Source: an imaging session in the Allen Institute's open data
# Fast motion quiets most cells in a column of visual cortex but drives many in one thin sheet

When stripes raced across the screen, most neurons in this mouse's primary visual cortex became less active than they were in front of plain grey. At 234 µm below the surface the suppression was almost unanimous: 86% of cells fell below their resting level and 2% rose above it. Only 38 µm higher, 29% of cells were excited, many of them strongly. Another step up, that share was down to 9%.

Mouse visual cortex is usually described as a fine mixture of cells with different preferences. In this patch the mixture held from side to side, but sensitivity to fast motion was sharply layered. The same column also broke into a rhythm whose pitch depended on the stimulus, and it responded to one grating differently according to which others were shown with it.

## The circuit and the experiment

Signals from the eye reach primary visual cortex through the thalamus. They arrive most densely in layer 4, pass up to layers 2 and 3, and leave for many distant targets from layer 5. Thalamic input also drives inhibitory cells, so a stimulus can lower a neuron's firing as well as raise it. The cortex is known to favour slower rates of change than the thalamus that feeds it (Camillo et al., 2020), which means that fast signals are weakened somewhere along the way.

The mouse was a female of seven and a half months. Excitatory and inhibitory neurons alike carried the calcium indicator jGCaMP8s, tethered to ribosomes to keep it in the cell body (Grødem et al., 2023). The two classes cannot be told apart here, though most cortical neurons are excitatory. Eight planes, each 400 µm square and lying 52 to 314 µm deep, were imaged about 11 times a second and yielded 3,313 cells.

Cell bodies were small and crowded from 121 to 234 µm, with cross-sections near 87 µm². At 273 and 314 µm they were sparser and larger, near 120 µm². That step looks like layer 4 lying on layer 5, although it is shallower than usual. The layer names below are therefore inferences. No upper border of layer 4 was evident, so the 196 µm plane could belong to layer 3.

The mouse had no task and sat still on 81% of trials. Gratings of one stripe width drifted in one of eight directions for two seconds, with one second of grey between them and an occasional blank trial. In "slow" blocks they always drifted at one cycle per second (1 Hz), with contrasts from 5 to 80%. In "mixed" blocks contrast stayed at 80% and the rate ranged from 1 to 15 Hz, or 25 to 375 degrees per second. The 14-minute blocks ran slow, mixed, slow, mixed, with six minutes of grey in the middle. The cells' responses place each grating one second before its logged time, and timings here follow the cells.

"Rest" means activity during the last five minutes of that long grey period while the mouse was still. Responses are percentage changes in fluorescence (ΔF/F) above or below rest. "Fast" means 8 or 15 Hz.

## Fast gratings suppress most of the column

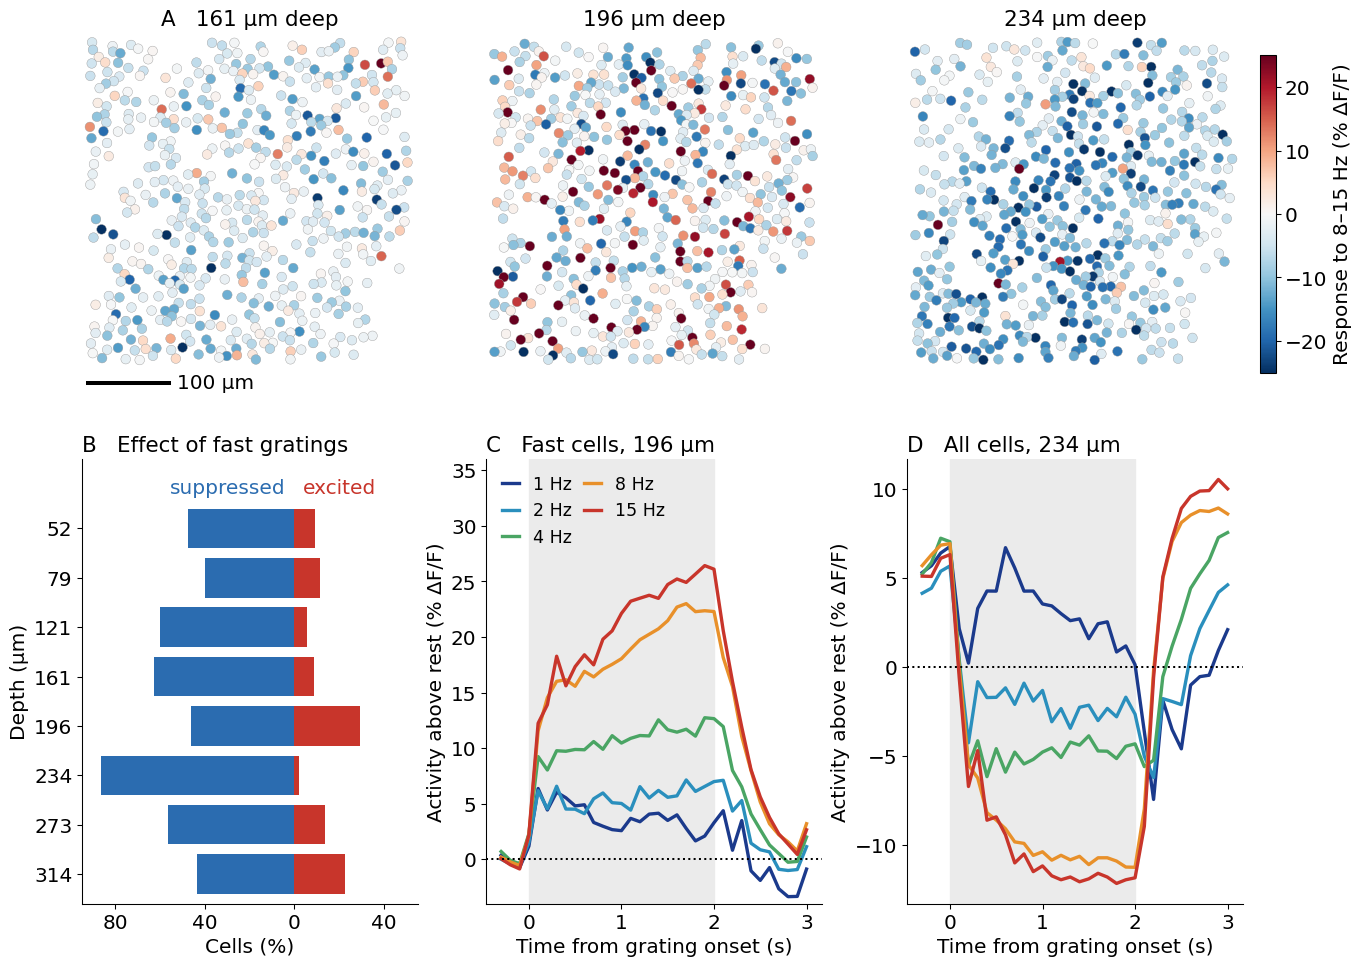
*A: each dot is a cell, coloured by its response to fast gratings averaged over directions. B: shares significantly suppressed or excited at each depth. C: fast cells chosen in the first mixed block and measured in the second. D: the whole plane beneath them. Shading marks the grating.*

Averaged over directions, fast gratings significantly suppressed 58% of all cells and excited 13%. In mixed blocks the column's activity, estimated from its calcium events, fell steadily with drift rate, from 124% of rest at 1 Hz to 54% at 15 Hz. At 234 µm, the plane most active at rest, it fell to 23%, and 72% of the cells there were below rest for every one of the eight directions. Most of the drop was complete within 0.2 seconds, and it lasted as long as the grating.

These cells were neither blind nor unhealthy. Half of them (49%) gave a response above 10% to their best direction at 1 Hz. Only 9% did so for fast gratings.

The choice of baseline does not explain the suppression. Compared with the interleaved blank trials, 79% of cells at 234 µm were suppressed, and 73% still were after all the glow from the surrounding tissue was subtracted. Across the column those shares were 49 and 40%. The 234 µm plane's mean response was −10% when the mouse was still and −11% on the 12 fast trials when it ran.

A cortex that simply failed to follow fast input would stay at rest. This one went below rest, so something either added inhibition or withdrew ongoing excitation. The likeliest mechanism is that inhibitory cells keep following the thalamus at rates where excitation of their neighbours has weakened. A fall in the thalamic input to these particular cells would look the same.

## One sheet is rich in cells that prefer fast gratings

At 196 µm, 164 of 557 cells were excited by fast gratings, against 47 of 525 in the plane above and 11 of 549 in the plane below. When each cell was judged at its own best direction, 45% at 196 µm gave a response above 10%, against 17% above and 9% below.

As a group, these fast cells responded more at every step in rate. Cells identified in the first mixed block gave 4, 6, 11, 19 and 22% at 1, 2, 4, 8 and 15 Hz in the second, half an hour later. Of 145 cells excited in the first block, 127 were excited again and none had become suppressed. They were also sharply tuned: the median cell gave 57% in its best direction and −2% at right angles to it. That argues against their being mainly parvalbumin interneurons, which are usually broadly tuned.

The sheet is not a solid layer of one cell type. Another 46% of its cells were suppressed, and the two kinds were intermingled with no detectable clustering. Fast cells made up 24 to 36% of every quarter of the field. They were common among both dim and bright cells, and they were no more correlated with cells directly above them than with distant ones, so light leaking between planes is an unlikely source.

Nor did the sheet have a monopoly on information. Its cells identified the direction of a 15 Hz grating on every held-out trial, but the plane below still managed 81%, where chance is 12.5%. Suppression itself, or the few cells that escaped it, said a good deal about the stimulus.

In primates, the upper part of layer 4 receives the fast magnocellular pathway from the thalamus and the lower part receives the slower parvocellular pathway (Balaram and Kaas, 2014). If both planes lie in layer 4, the order here is the same. My guess is that a class of fast thalamic axons ends preferentially near the top of mouse layer 4, or that a class of cells there is suited to following them. One column in one mouse cannot establish such a parallel. With only one plane passing through the sheet, its thickness is also uncertain, though it is probably under about 75 µm.

## Deep cells build up slowly

The large cells at 273 and 314 µm formed a second, weaker tier of fast responders, with 14% and 23% excited. Unlike the sheet's fast cells, they responded almost as well at 1 Hz. They also lacked the sheet's strong start. Half a second into a fast grating, excited deep cells stood at 5%, and by its end they had climbed to 12%. Fast cells in the sheet gained as much, but from a start of 16%.

In all, 47% of deep cells rose significantly between the early and late parts of a fast grating. The figure was 22% in the sheet, similar in the two shallowest planes, and 6% in the remaining three. At 1 Hz only 3% of deep cells rose.

A sluggish indicator is unlikely to be the whole explanation, because the deep cells' signal halved within about 0.3 seconds of the grating's end. The climb could reflect inhibition that tires during sustained fast input, or excitation that accumulates. It was not fixed. In excited deep cells it was nearly twice as large in the second mixed block as in the first, and on the few running trials they had reached 14% within half a second.

## The still cortex rings at a pitch set by the stimulus

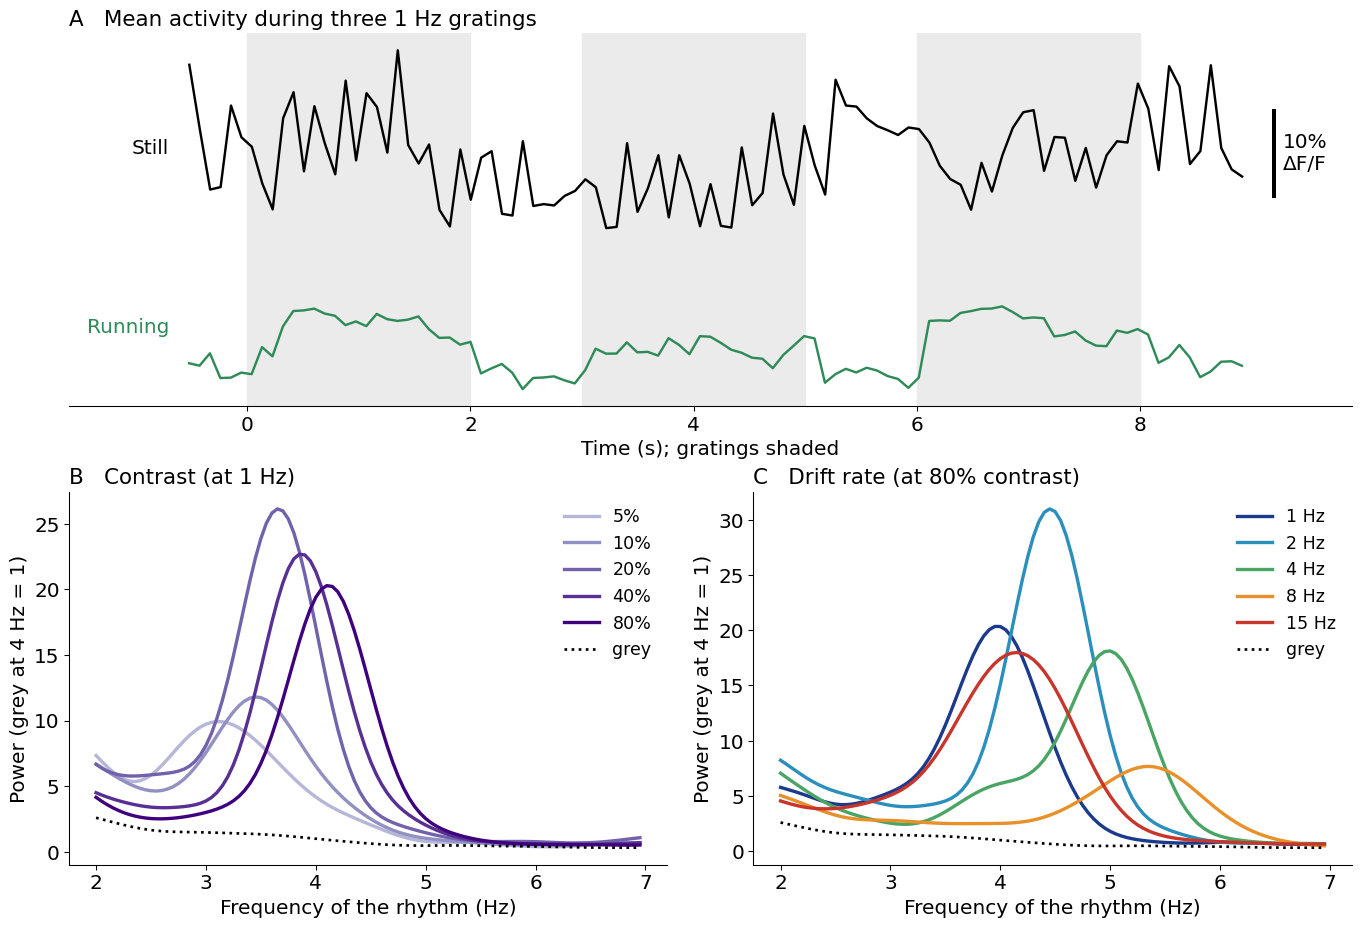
*A: population activity in a strongly rhythmic stretch and during running. B and C: the rhythm's spectrum for each stimulus while the mouse was still.*

While the mouse sat still, gratings often set the whole column pulsing about four times a second. Among slow-block trials at 20% contrast or more, 51% of 240 still trials had a rhythm stronger than 99% of comparable stretches of grey. None of 60 running trials did, and neither did any of 23 still blank trials.

The frequency was not fixed. It rose with each doubling of contrast, from about 3.45 Hz at 10% through 3.65 and 3.85 Hz to 4.1 Hz at 80%. It also rose with drift rate, from about 4.0 Hz for a 1 Hz grating through 4.45 and 5.0 Hz to 5.35 Hz for an 8 Hz grating. At 15 Hz it dropped back to 4.15 Hz. The two halves of the session agreed on each of these values to within about 0.25 Hz.

The cells were not merely following the stripes. The frequencies were mostly not multiples of the drift rate, and a quarter or less of the sustained rhythm's power kept the same timing across repeats of a grating. Brain movement is also unlikely, since the rhythm vanished during running, depended on contrast, and brightened nearly all cells together.

The rhythm went with weaker responses to slow gratings. At 40 to 80% contrast, the column averaged +3.4% during running, +0.5% during stillness without the rhythm, and −2.2% with it. It did not cause the suppression by fast gratings, which at 234 µm was deeper without the rhythm (−12%) than with it (−9%).

Visually evoked 3–5 Hz oscillations that reduce responsiveness are known in awake mice (Einstein et al., 2017), and they have been tied to the loop between thalamus and cortex (Nestvogel and McCormick, 2022). This is probably the same phenomenon. The orderly change in pitch suggests an oscillator whose silent phase ends sooner when it is driven harder. On that reading, the drop at 15 Hz would mean that the oscillator's input is past its preferred rate. That part is a guess.

## Suppression lingers after slow gratings but not fast ones

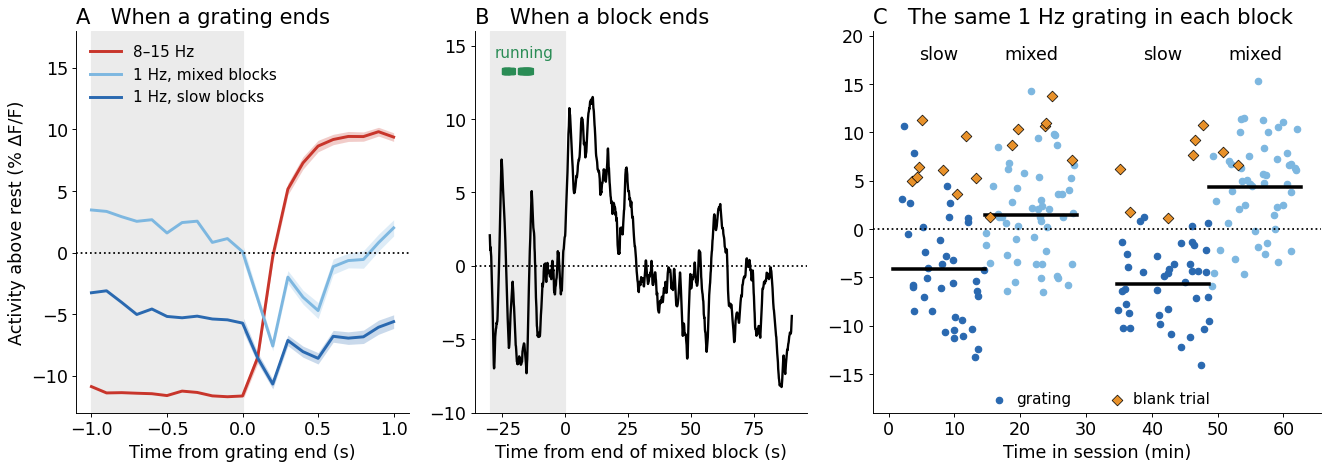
*Mean activity at 234 µm. A: the end of a grating at 80% contrast. B: the end of the first mixed block. C: the same grating on still trials, with bars at its block means and blank trials for comparison.*

When a fast grating ended, the cells at 234 µm were back at rest within about 0.2 seconds and then overshot, averaging +9% in the second half of the grey interval. When a slow, high-contrast grating ended, they instead dipped sharply, then averaged −1% in mixed blocks and −7% in slow blocks. This trough was graded by contrast and absent after the faintest gratings.

The overshoot looks like a rebound from inhibition, but the plane sat nearly as high on blank trials, at +8% in mixed blocks and +6% in slow ones. The most suppressed quarter of cells did overshoot more than the least suppressed (+14% against +5%), but they were also higher on blank trials (+11% against +2%).

The raised state outlasted the block. After the first mixed block ended, these cells averaged +7% for 20 seconds with the mouse motionless, and they took about 30 seconds to settle. The elevation was largest at this depth, but it could be followed to its end only once, and the mouse had run about 15 seconds before the block ended. The highest later 20-second stretch of grey, at +4%, also followed a run.

Repeated stimulation therefore seems to lift the background activity of putative lower layer 4, perhaps for tens of seconds. Fast gratings mask that background only while they are on, whereas strong slow gratings leave a suppression that lingers. Slow adaptation of inhibition or of thalamic firing could produce the lift, and so could heightened arousal.

## The block matters more than the last trial

One grating, 1 Hz at 80% contrast, appeared in all four blocks. During it, the 234 µm plane averaged −4.0, +1.4, −5.6 and +4.2% in turn. These levels all lie below those of blank trials, so the grating suppressed the plane throughout, but about half as deeply in mixed blocks. Across the column, 73% of cells were more active in the mixed block both times, and 8% were less active both times. Cells tuned to the grating's direction gave 32% in slow blocks and 44% in mixed ones.

On average the change appeared in 95% of the cells that fast gratings suppressed and half of those they excited, although the gap was narrower in raw fluorescence near the switches (89 against 73%). It was present within three minutes of each switch. Raw fluorescence stepped up both times, and the pattern held with and without the rhythm, so slow drift in the recording is not a sufficient explanation.

The preceding trial did much less. Within mixed blocks, the response to this grating was +3.1% after a fast grating and +1.7% after a slow one, a difference within the noise. Repeating a direction did not measurably tire the cells tuned to it either. Their response was 101% of normal, give or take 5%.

Mixed blocks had the higher average contrast, so adaptation to contrast alone should have weakened responses in them. But they showed 1 Hz gratings only a fifth as often, so the circuit may simply have been less adapted to that rate. Alternatively, cells held down by frequent fast gratings may grow more excitable. Mixed blocks always followed slow ones and the pupil was not measured here, so a difference in alertness remains possible.

## Preferences hold while activity shifts

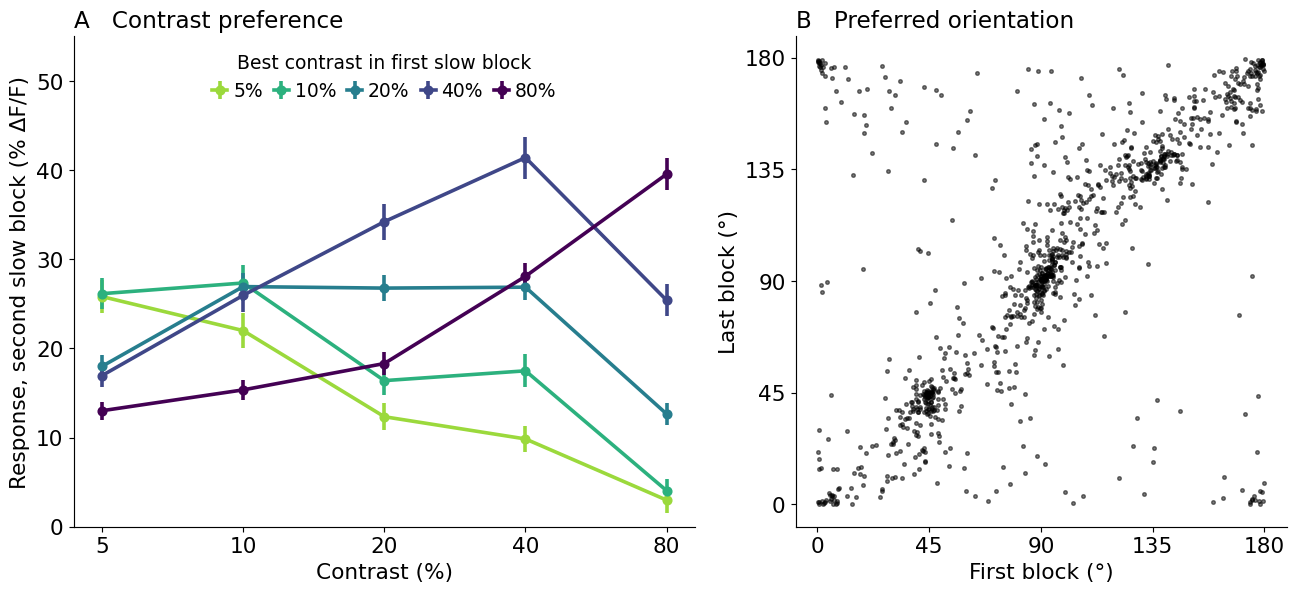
*A: cells grouped by their best contrast in the first slow block and measured in the second. B: each cell's preferred orientation early and late in the session.*

Beneath these swings, cells kept their preferences. Among 1,021 cells that responded well in the first block, preferred orientation had moved by a median of 7° in the last block, 48 minutes later. Randomly paired cells differed by 45°. Orientations were shown only in 45° steps, so small shifts could have been missed.

Cells also roughly kept a preferred contrast, and it was often a faint one. Of 1,457 cells that responded well in the first slow block, 30% did best at 5 or 10% contrast, as many as did best at 80%. In the second slow block 72% of these faint-preferring cells did so again, and the group gave 26% at the lowest contrast and under 4% at the highest. They were not simply cells that like a blank screen, because they gave 10% on blank trials and 1% to faint gratings at the wrong orientation. The column as a whole identified the direction of a 5% grating on 89% of held-out trials.

Excitatory cells that prefer low contrast have been reported before, along with somatostatin interneurons that come on at high contrast and could suppress them (Millman et al., 2020). That mechanism probably applies here. One detail disagrees: that study found almost no such cells in layer 5, whereas they made up 26 to 32% of responsive cells in the two deepest planes. A looser definition of preference, the indicator, the mixture of cell types or a mistaken layer assignment could account for this.

In this column, stronger or faster stimulation mostly changed which cells were active, and it often lowered the total. The most testable result is the sheet. If it is a general feature of mouse visual cortex, finely spaced planes in other animals should find fast cells concentrated just above a band of small cells that fast motion almost uniformly suppresses.

